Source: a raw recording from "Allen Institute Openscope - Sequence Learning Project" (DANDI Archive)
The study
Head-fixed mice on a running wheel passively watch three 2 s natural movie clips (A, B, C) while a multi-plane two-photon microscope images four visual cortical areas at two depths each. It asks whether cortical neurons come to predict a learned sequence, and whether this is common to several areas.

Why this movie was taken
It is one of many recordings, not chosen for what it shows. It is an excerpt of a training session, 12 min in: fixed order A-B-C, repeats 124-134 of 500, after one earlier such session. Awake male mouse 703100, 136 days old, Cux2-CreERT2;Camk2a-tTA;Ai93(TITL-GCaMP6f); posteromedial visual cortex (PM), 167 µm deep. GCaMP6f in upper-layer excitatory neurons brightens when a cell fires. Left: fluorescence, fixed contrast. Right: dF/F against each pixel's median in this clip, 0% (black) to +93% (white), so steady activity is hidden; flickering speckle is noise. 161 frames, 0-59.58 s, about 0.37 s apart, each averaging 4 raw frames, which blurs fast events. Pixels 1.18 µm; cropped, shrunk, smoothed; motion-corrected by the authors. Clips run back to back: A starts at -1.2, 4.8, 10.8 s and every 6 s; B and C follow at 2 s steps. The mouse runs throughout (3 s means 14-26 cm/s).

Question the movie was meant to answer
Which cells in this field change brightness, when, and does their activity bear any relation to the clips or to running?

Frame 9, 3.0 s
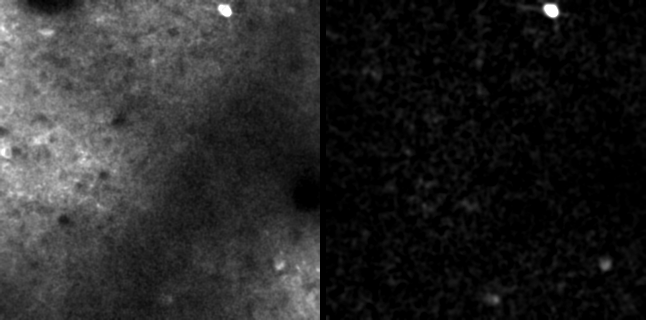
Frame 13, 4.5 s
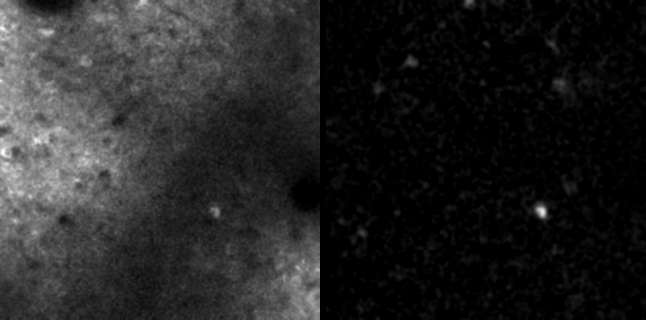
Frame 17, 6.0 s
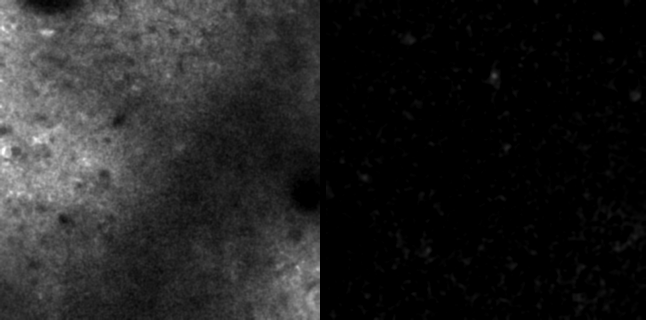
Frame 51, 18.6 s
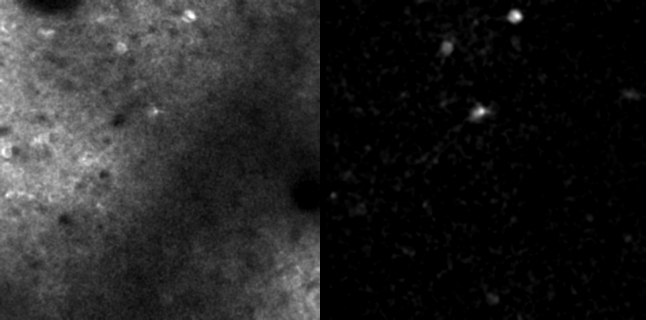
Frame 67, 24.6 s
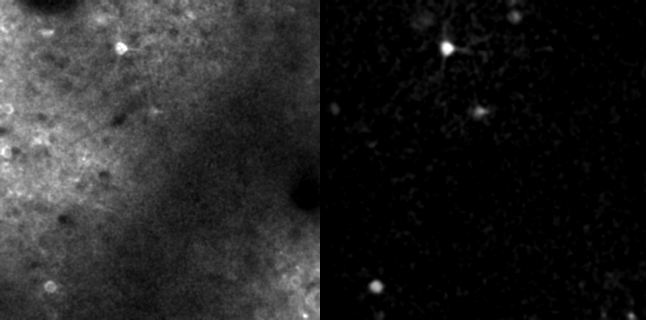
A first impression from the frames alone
The top-edge neuron shows two components, a slow ramp during B and a saturating jump near C onset, and the jump could depend on B being followed by C. Seen: in several cycles the cell glows moderately from 0.6 to more than 1 s before C (2.6, 8.2, 20.1, 32.0, 43.6-43.9 s). It then goes beyond the display range close to C onset (3.0, 8.9, 14.9, 32.8, 38.7, 45.1, 51.0, 57.0 s), often within a frame or two. The two parts can separate: at 55.9 s a strong burst comes early, decays partly, and the jump still arrives on time at 57.0 s. From the earlier random-order recording, the cell was lit at the end of B whatever followed, and not at C onsets without B. That assigns the ramp to B. What is reported there does not show whether the large jump also occurs when B is followed by A, B or grey. Inference: the jump could be late-B content, a response to B ending, or a B-then-C conjunction that a single presence/absence score would hide.

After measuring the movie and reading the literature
Neuron marks two moments of one clip
One neuron in a mouse's visual cortex fires during film clip B and again around its end, and in a random-order recording from the day before the second burst came in all 11 showings of B, whether another clip or a blank screen followed, so it did not need clip C.

Two tests this question needs could not be run: ordered against random order within one session, and the clip's own frames at full time resolution. So what follows shows that the end-of-B burst did not need C on the previous day; why it occurs, and whether C adds to it after more training, are untested.

One neuron at the top edge of this posteromedial field fires around the switch from clip B to C. In 10 of 10 ordered cycles it glows during B (dF/F 0.24-0.97) and then peaks at 1.07-1.39 within 0.01-0.34 s of the switch. The display clips the flash, but rim pixels that never clip agree. The reader's two parts come apart clearly in only 2 or 3 of these 10 cycles, or 5 after deconvolution, and the average ordered trace simply climbs. From this movie alone, one accelerating rise would be a fair reading of most cycles.

The previous day's random-order recording separates them better. The same soma, registered and with its neighbour masked, shows a peak at B's end in 11 of 11 presentations, with a dip before it in 10 of 11. A simulation shows that frame averaging cannot carve a dip into one sustained event; noise can do so in 7-19% of cases, too rarely for 10 of 11. The second peak averages 0.31 before B (4), 0.32 before A (1), 0.30 before C (2) and 0.33 before grey (4). C after grey or A does nothing in 3 of 3, and 13 of 13 other clip ends are flat. A requirement for B-then-C is rejected there. With two C events, an extra contribution below about 40% would have been missed.

Late-B images or B's disappearance? The fitted start slightly before the switch leans to the first, but the intervals overlap or nearly touch, comparison cells scatter and the two movies disagree. I leave it open.

The second peak is three times the first in the ordered movie and equal to it in the random one. Learned order could do that. So could a day's drift: matched cells change amplitude widely, and the one A-B-C run inside the random movie gave only 0.35.

The nearest paper opened, PMC8397750, reports that V1 neurons answer natural movies in several precise episodes whose rates vary partly independently across weeks. That covers two bursts and unequal change. What is left as new is a single PM cell with a successor control. PMC10849505 makes a training effect near transitions conceivable. No source paper was found.

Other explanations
1) Jump requires B-then-C, or is a C-onset response: about 3% for the random day, up to 15% for some essential C part in the trained, ordered session. For: large jump at C onset in 10 of 10 ordered cycles. Against: second peak in 9 of 9 B presentations not followed by C; 3 of 3 C onsets without B flat.
2) Offset response selective for B: about 40%. For: peak falls just after the switch and precedes grey in 4 of 4. Against: fitted start slightly before the switch; no response at A or C ends. Not excluded.
3) One continuous rise: about 5%. For: 7-8 of 10 ordered cycles show no clear dip and the mean ordered trace has none. Against: dip at a consistent time in 10 of 11 random presentations and the two clear ordered cycles.
4) Averaging, projection or excerpting: about 2%. A single sustained event averaged four-fold gives no dip (0.00), while two true events do (0.43-0.55 of the peak); Poisson noise in one sustained event gives a dip over 15% in 7-19% of simulations, so isolated dips are weak but 10 of 11 at one time is not explained. Clipping hides jump size, not presence. Median dF/F hides only steady signal; traces came from the left panel. The 60 s excerpts limit the successor counts.
5) Motion or neighbour: about 2%. Six ROI placements agree; neighbour masked.
6) Larger ordered jump: day-to-day gain drift or focal plane (likeliest), indicator nonlinearity, or learned order; not distinguishable here.

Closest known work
NEAREST: PMC8397750 (opened, passages read). Same: mouse visual cortical neurons answer a repeated natural movie in brief time-locked episodes; many neurons have more than one, and episode rates vary across weeks in partly independent patterns within a neuron. Differs: V1, GCaMP6s, weeks, no change of clip order. Left as new: one PM cell whose end-of-clip episode is shown to be independent of the successor in 11 presentations.
PMC10849505 (opened, passages read). Same: layer 2/3, fixed gapless sequence, successor varied; after training more cells are active at or just before transitions. Differs: V1, 250 ms gratings, population analysis, omission effect.
PMC8397766 (not opened; abstract): drift of natural-movie responses across sessions.
PMC10619982 (not opened; abstract): movie-selective segments ('movie-fields') across the visuo-hippocampal network.

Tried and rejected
Onset timing to split late content from offset: inconclusive. Field-wide clip-locked cells: 32 of 62 here and 45 of 73 in LM of this mouse, but 0 of 74 and 10 of 75 in two other mice; these do not bear on this cell. Matching by active-pixel peaks failed for this cell (nearest peak 10.5 px off, the distance to its neighbour), so the affine position and mean image were used. The first draft said deconvolution keeps two components in the ordered movie; counted, that holds in 5 of 10 cycles, so it was narrowed. Running at frame resolution and raw frames were not available.

